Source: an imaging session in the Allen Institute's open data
# A familiar picture slowly sets the level of VIP activity in visual cortex

VIP interneurons in mouse visual cortex are best known for reporting the state of the animal: that it is running, aroused or surprised. In this session they also cared a good deal about which picture was on the screen. As one familiar picture flashed again and again, the cells settled over about five seconds to a level characteristic of that picture. The levels for the strongest and weakest pictures differed fourfold, although the mouse ran at the same speed through both. A change of picture, the event the mouse had been trained to detect, usually quietened the cells for several seconds.

The mouse made this easy to see by neglecting its job. It ran for most of the hour and hardly licked while running, so hundreds of picture changes passed without a stop or a reward to confuse them. When it did sit still to work, its VIP cells fell almost silent.

## The circuit and the experiment

VIP cells, named for the vasoactive intestinal peptide they contain, are inhibitory neurons whose main targets are other inhibitory neurons, the somatostatin (SST) cells. SST cells inhibit pyramidal cells and also inhibit VIP cells in return. The two types thus form a rough seesaw, and when the VIP side rises, pyramidal cells can be released from some of their inhibition. Other work shows that locomotion raises VIP activity, and during visual stimulation SST activity too (Pakan and colleagues, eLife, 2016), and that high-contrast gratings suppress VIP cells (Millman and colleagues, eLife, 2020).

The recording comes from the Allen Institute's Visual Behavior project. VIP cells carrying the calcium indicator GCaMP6f were imaged 175 µm deep, in layer 2/3 of primary visual cortex, in a five-month-old female mouse on a running disc. A natural picture appeared for a quarter of a second, followed by half a second of grey. After a series of ten or more repeats it changed to another of eight pictures, and a prompt lick earned water. Occasionally a flash was omitted. The mouse knew the pictures from 14 earlier sessions but had met omissions in only one. Five minutes of grey screen came before and after the hour-long task, and a short film, shown ten times, ended the session.

The field held 24 labelled profiles, called cells here. Eight were bright cell bodies with large signals. Most of the others were dim, and some probably consisted of dendrites, so a few may belong to the same neuron. Activity is given as the percentage by which fluorescence exceeded its resting level, averaged over all 24 unless stated otherwise. Values near 2% are at the floor set by noise.

## The cells were quietest when the mouse sat still

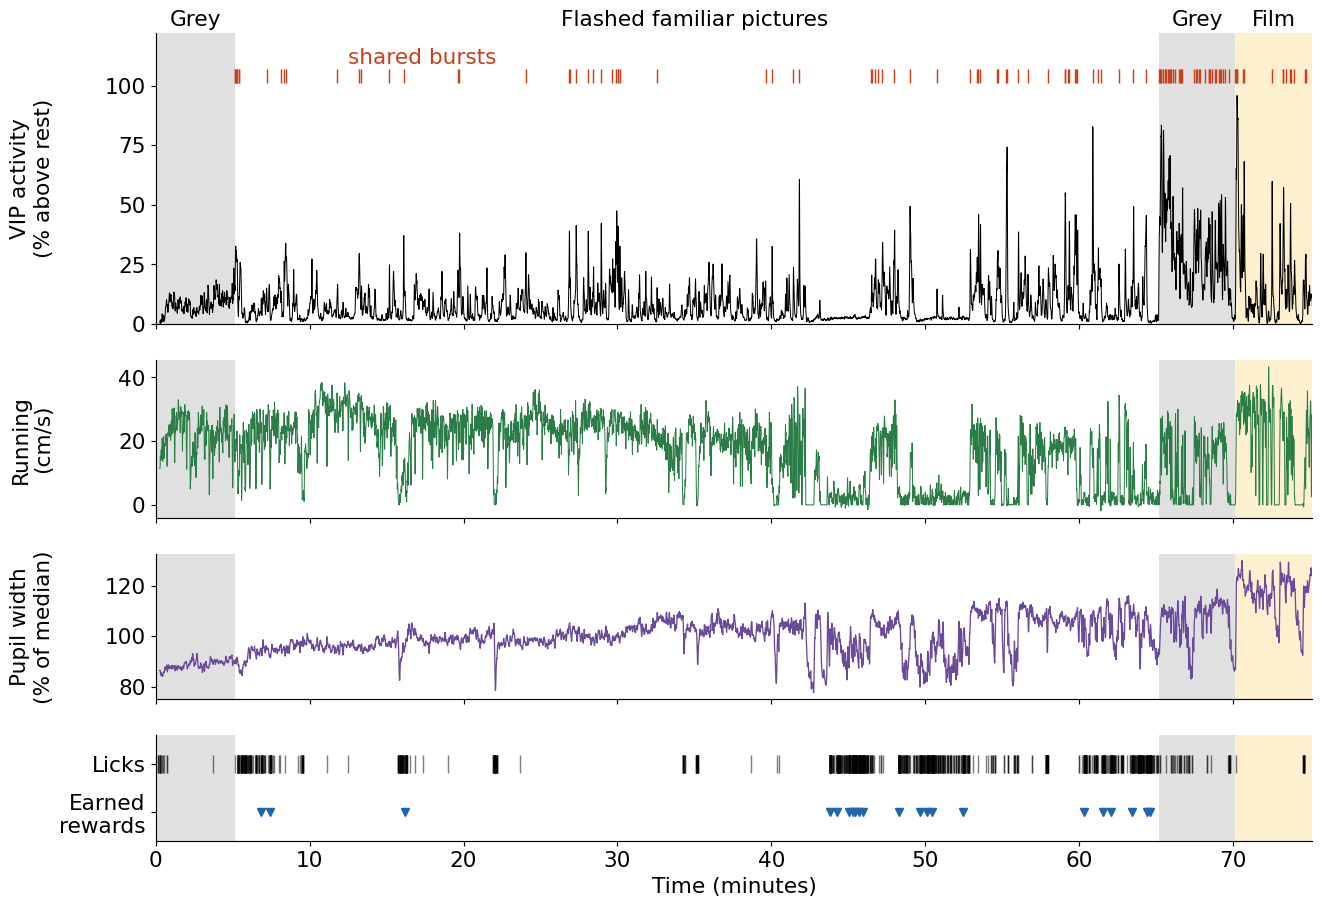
The mouse spent 96% of the first 35 minutes of the task running, at about 22 cm/s. Later it alternated between running and sitting still to lick. It responded to only 5 of 252 changes that arrived while it ran, but to 16 of 35 that arrived while it was still. Even then it was partly guessing, since it also licked after 24% of comparable unchanged flashes.

VIP activity averaged 8.2% during running and 3.3% during stillness, and 21 of the 24 cells were reliably more active during running. Once the mouse was moving, its speed made little difference. At 18 clear starts from rest, the cells followed the movement and peaked about three seconds into it. One cell seemed to be suppressed by running and excited by reward, but its brightness tracked small displacements of the brain, so it was probably moving in and out of focus.

The average gave no warning of a decision. Activity did not build before 212 bouts of licking; it changed by −0.5 percentage points, give or take 0.7. The cells were less active before detected changes than before missed ones, but most detections happened during stillness. Within stillness the few hits and misses followed similar levels, 4.4% and 4.3%. The 21 earned rewards produced no rise either. This differs from the cortex-wide VIP response to reward seen during early learning of an auditory task (Szadai and colleagues, eLife, 2022), perhaps because reward was no longer news to this mouse.

The still mouse's cells were quiet whether or not it licked, so they seem to have followed locomotion and arousal rather than engagement in the task. The likely cause is the neuromodulatory drive, including acetylcholine, that accompanies running, though it was not measured here.

## Each picture set its own level

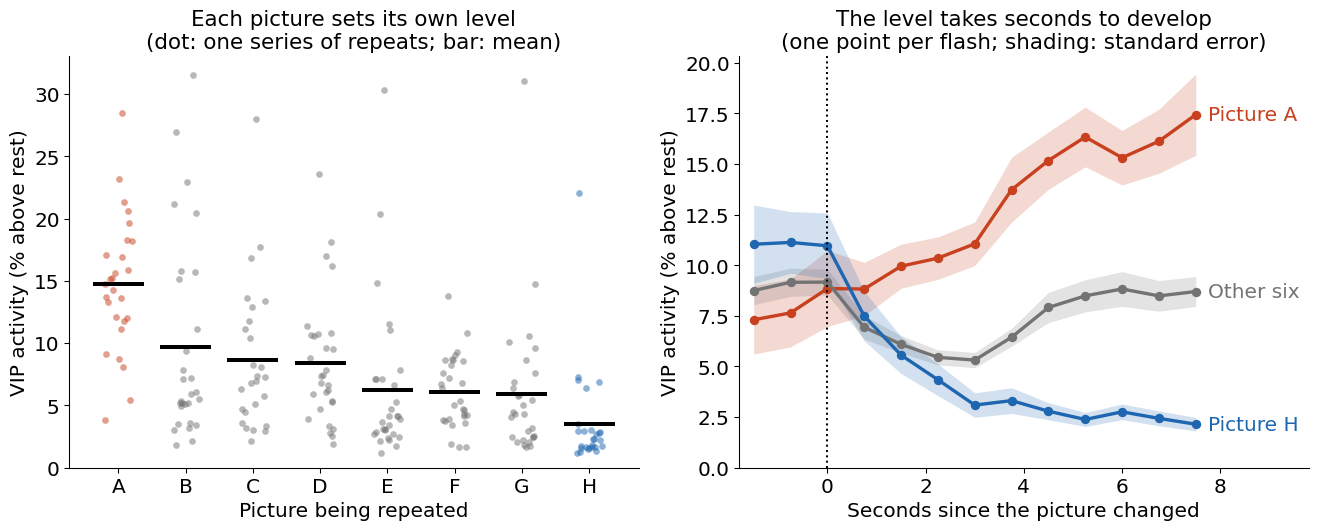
Across 226 series of repeats seen while running, activity from the fourth flash onward averaged 14.7% for the most effective picture, here called A, and 3.5% for the least effective, H. The other six lay between 6% and 10%. Picture identity accounted for about a quarter of the variation from one series to the next, and 20 of the 24 cells distinguished the pictures far beyond chance. The levels from the earlier and later halves of the data agreed (correlation 0.81), with A on top and H at the bottom in both, though the middle six changed places.

The cells largely shared their preferences. Picture A was the best for 14 cells, and H was the worst for at least half. The most active cell averaged 107% with A and 14% with H, and without that cell the population still showed more than a threefold difference. There was individual taste as well. The pattern across cells during the grey gaps identified the current picture in 52% of held-out series, where chance is 12.5% and overall level alone gave 26%. Calcium signals outlast spikes, so this need not mean that the cells held a memory of the picture.

Measured behaviour does not explain the effect. The mouse ran at 23 cm/s with A and 22 cm/s with H, and its pupil was, if anything, slightly wider with H. Speed, pupil and gaze together identified the picture in only about 18% of series. Nor does stray light from the screen explain it, since the difference was just as large during the grey gaps. Running did amplify the effect: in the still mouse, A and H gave only 4.5% and 2.2%.

A plausible mechanism is that each picture loads the seesaw differently. A picture that puts strong contrast over this patch of the visual field should recruit SST cells and hold VIP cells down. One that is faint there should leave them free, or even drive them, as low-contrast gratings do in the work of Millman and colleagues. Neighbouring VIP cells see much the same part of the picture, which would explain their agreement. This remains a guess, because SST cells were not recorded and the content of the pictures could not be examined.

## Most changes quietened the cells for about four seconds

The right-hand panel above shows how slowly these levels developed. Across 231 changes during running, activity fell from 9.9% just before the change to 7.4% over the next few seconds. Eighteen cells fell reliably and none rose. About two-thirds of changes brought a fall; a change to A raised activity, and leaving one of the three weakest pictures did nothing on average. Unchanged flashes equally late in a series brought no fall (9.0% to 9.2%). Nor did most of the task's 33 sham changes, though a few large drops lowered their mean by two points. The mouse slowed at a change, by about 1 cm/s, but the cells fell just as far on the 94 occasions when it did not slow.

Fluorescence, which lags firing, was lowest at the fourth and fifth flashes, two to three seconds after the change, and had largely recovered by the seventh. Within a series it climbed from 6.2% over flashes two to four to 8.9% over flashes eight to eleven, with speed and pupil unchanged. Seventeen cells showed this climb and none showed the reverse. It was more than calcium piling up, because firing inferred from the fast rises in fluorescence grew about 2.5-fold. The climb was an average tendency, present in 58% of individual series, and reliable only for the three most effective pictures. With A, activity rose from about 10% to 16%. With H, it sank to the floor and stayed there.

The simplest account is adaptation. A fresh picture would drive unadapted pyramidal cells, which drive SST cells, which suppress VIP cells. As repetition weakens that chain, the VIP cells escape, unless the picture is strong enough to keep them down. Heintz and colleagues (Nature Communications, 2022) found similar trends during ten seconds of high-contrast stimulation: most SST cells weakened while VIP cells strengthened.

A rival account is expectation. A trained mouse may know that one change is never closely followed by another, and VIP activity might grow as the next becomes possible. The session cannot exclude this. However, a clock for the task should run for every picture, and this one failed for H while running in a mouse that was hardly playing.

## The cells kept different time between flashes but agreed about omissions

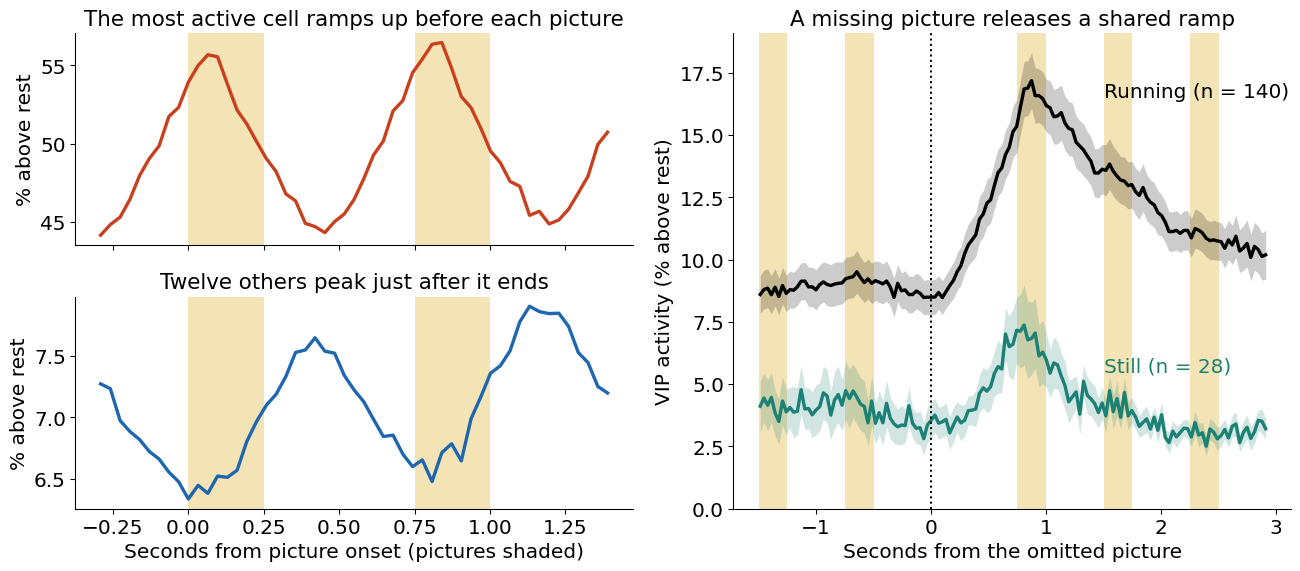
With familiar pictures, VIP cells are known to ramp up during the grey gap and to be cut off by the next flash (Garrett and colleagues, eLife, 2020). Here that pattern belonged to a minority. Fifteen cells were reliably locked to the flash cycle, and only three of them peaked around picture onset. One of those three may include a dendrite of another. The clearest was the most active cell in the field, which began to climb about 300 ms before each picture and turned down about 70 ms after it appeared.

The other twelve ran in nearly the opposite phase. Their fluorescence peaked 320 to 540 ms after picture onset, which implies firing late in the picture or just after it vanished. This ripple was small, about one percentage point against eleven in the ramping cell. Its timing could depend on the picture: one bright cell peaked near 280 ms for two pictures and some 200 ms later for a third, in both halves of the data. Such cells probably receive picture-specific excitation, or rebound from inhibition, whereas the ramping cell behaves as though a steady drive were interrupted by every flash.

Omissions brought the two groups together. Over 173 omissions, 21 of the 24 cells rose and none fell. Activity left its usual course about 230 ms after the picture was due, doubled from 7.7% to 15.8%, and turned down about 120 ms after the next picture arrived. The rise was 7.3 points during running and 3.3 during sustained stillness, though some very large ones came in brief pauses. The mouse tended to speed up slightly, but the response was equally large when it did not. Single omissions were unreliable: only 42% produced a rise clearly outside the range for ordinary flashes, and the largest fifth supplied 60% of the total response.

Activity rose whichever picture was omitted, even H, in keeping with the description of this signal as unspecific (Najafi and colleagues, iScience, 2025). The rise identified the missing picture on about 18% of omissions, but that is a weak test, since activity after as few ordinary flashes managed only about 25%. It need not be a prediction error, since a cell held down by each flash would also climb whenever the grey lasted longer than usual.

## The cells burst together across the whole field

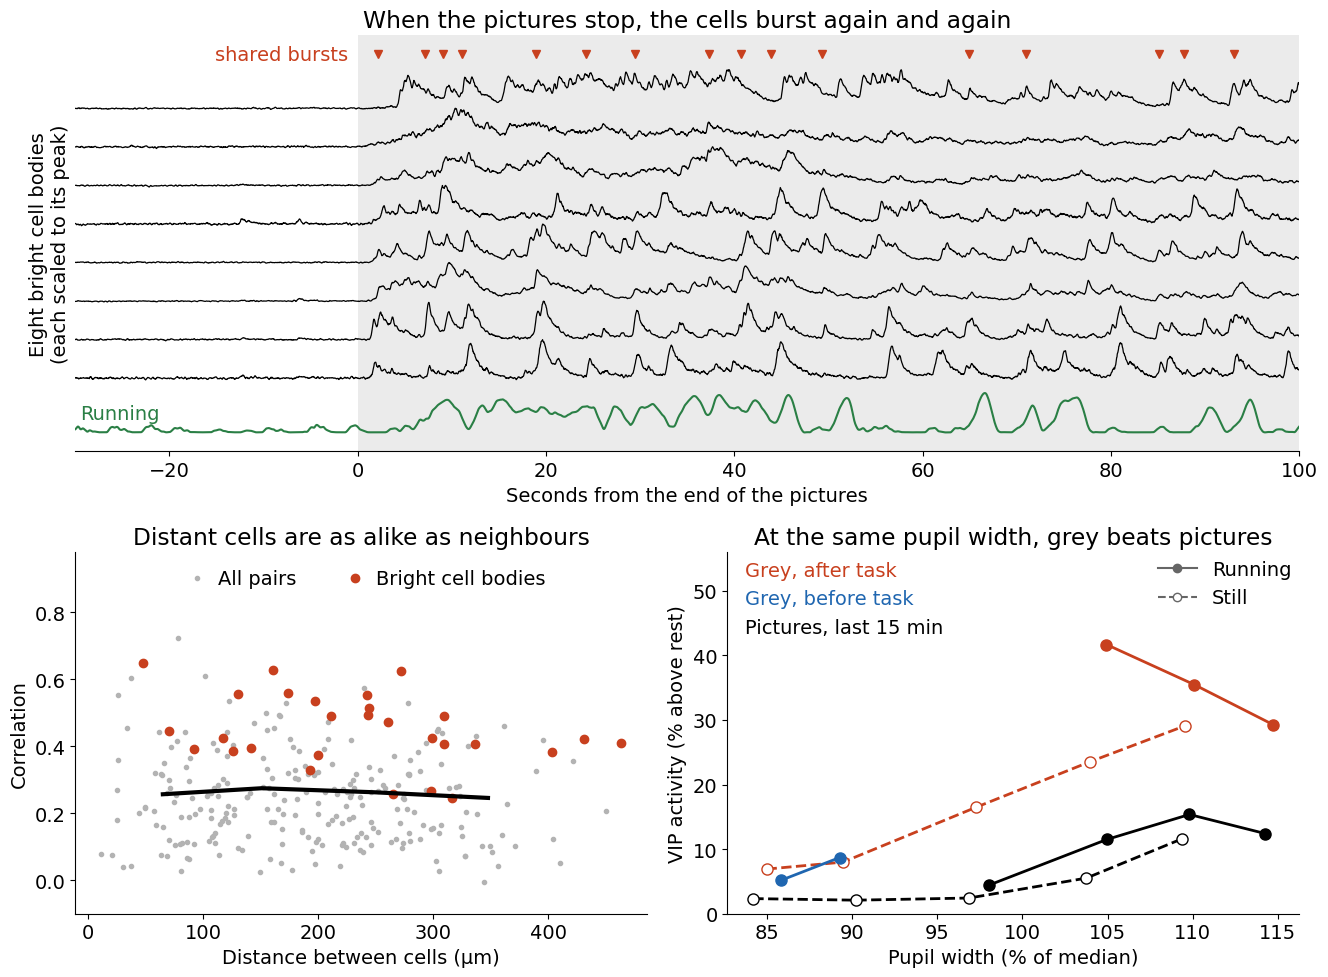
On top of the slow levels came abrupt shared bursts, in which at least a third of the cells brightened within the same half second. There were 67 during the task. Cells with the same individual activity but scrambled relative timing produced at most one. A typical burst involved nine cells, spanned 450 µm and faded by half within a second. The eight bright cell bodies showed the same synchrony on their own.

Sixteen bursts followed omissions, about four times the chance share. The rest obeyed the quiet period after a change. During running they occurred on 0.3% of flashes two to five, against 1.7% of later flashes. They came with no consistent change in speed, but with a 1% widening of the pupil and a brain displacement of under a micrometre, so some may accompany an unseen fidget. Displacement alone did not create them: of 795 larger jolts, only 4% coincided with a burst.

Distance hardly mattered. Once pictures, running, pupil and brain movement were allowed for, cells less than 100 µm apart had a correlation of 0.27, and cells more than 300 µm apart 0.25. The bright cell bodies averaged 0.45, with a slight and unreliable decline over distance. This suggests an input that blankets the field, such as neuromodulatory or long-range cortical axons. The cells may also amplify one another, since some VIP cells release acetylcholine onto their own kind (Granger and colleagues, eLife, 2020). Either way, any disinhibition they deliver in a burst would reach the whole patch of cortex at once.

## The same grey screen gave four times more activity after the task

In the opening grey period the mouse ran almost continuously, yet VIP activity during running averaged only 8.4% and there was not one shared burst. In the closing grey period it ran more slowly, 18 against 22 cm/s, yet activity during running averaged 34.5% and bursts came seven times a minute. Twenty cells at least doubled their activity. The focal plane drifted somewhat over the hour, but cells that had dimmed showed the increase as well as cells that had brightened.

The upper panel above shows the transition, which was especially stark because the task ended on picture H with the mouse still. Within five seconds activity leapt from 2% to about 40%, before the mouse ran or its pupil widened. Activity during running was 52% in the first minute and stayed between 27% and 31% for the next four. The population did not go on echoing the rhythm of the vanished flashes.

That leap suggests a rebound from an hour of stimulation, but arousal may have sustained the high level. The pupil during running was 24% wider than in the opening grey period, and when the mouse stopped and its pupil shrank to the early size, activity sank to about 9%. That compares a still mouse with a running one, however, and pupil width was an imperfect guide: it grew by a tenth over the first 35 minutes of the task while activity stayed level. The session cannot separate the two causes.

Pupil and speed do not explain the contrast with the pictures. With a matched wide pupil and the same speed of 18 cm/s, the cells reached 35% on grey and only 15% during the last quarter hour of flashes. The film's first showing drove them to 45%, its second to 16% and its third to 8%, at similar speeds. Later showings stayed below 19%. The film's onset also set the resting mouse running and widened its pupil by a third, so the first surge may be a startle. Yet the first ten seconds of the task also doubled activity, with no rise in speed or pupil, hinting that a new kind of stimulus itself excites the cells.

## What the session suggests

One reading ties these results together. Arousal supplies a broad drive to the VIP cells, and familiar pictures apply a brake. The strength of the brake depends on the picture, is greatest just after a change and eases with repetition. An omission lifts it briefly, and the end of the task lifts it altogether. A still, calm mouse has little drive to release, so its cells stay quiet and differ little from picture to picture.

The levels, timings and bursts are measurements from one small field in one mouse that mostly ignored its task. The brake is an inference, and some pictures may excite the cells as well: early in the session, the average picture left activity near its level on the opening grey screen, and picture A raised it. If SST cells are the brake, they should show the mirror image of these results in the same patch of cortex, responding most to picture H, least to picture A, and most strongly in the first seconds after a change.

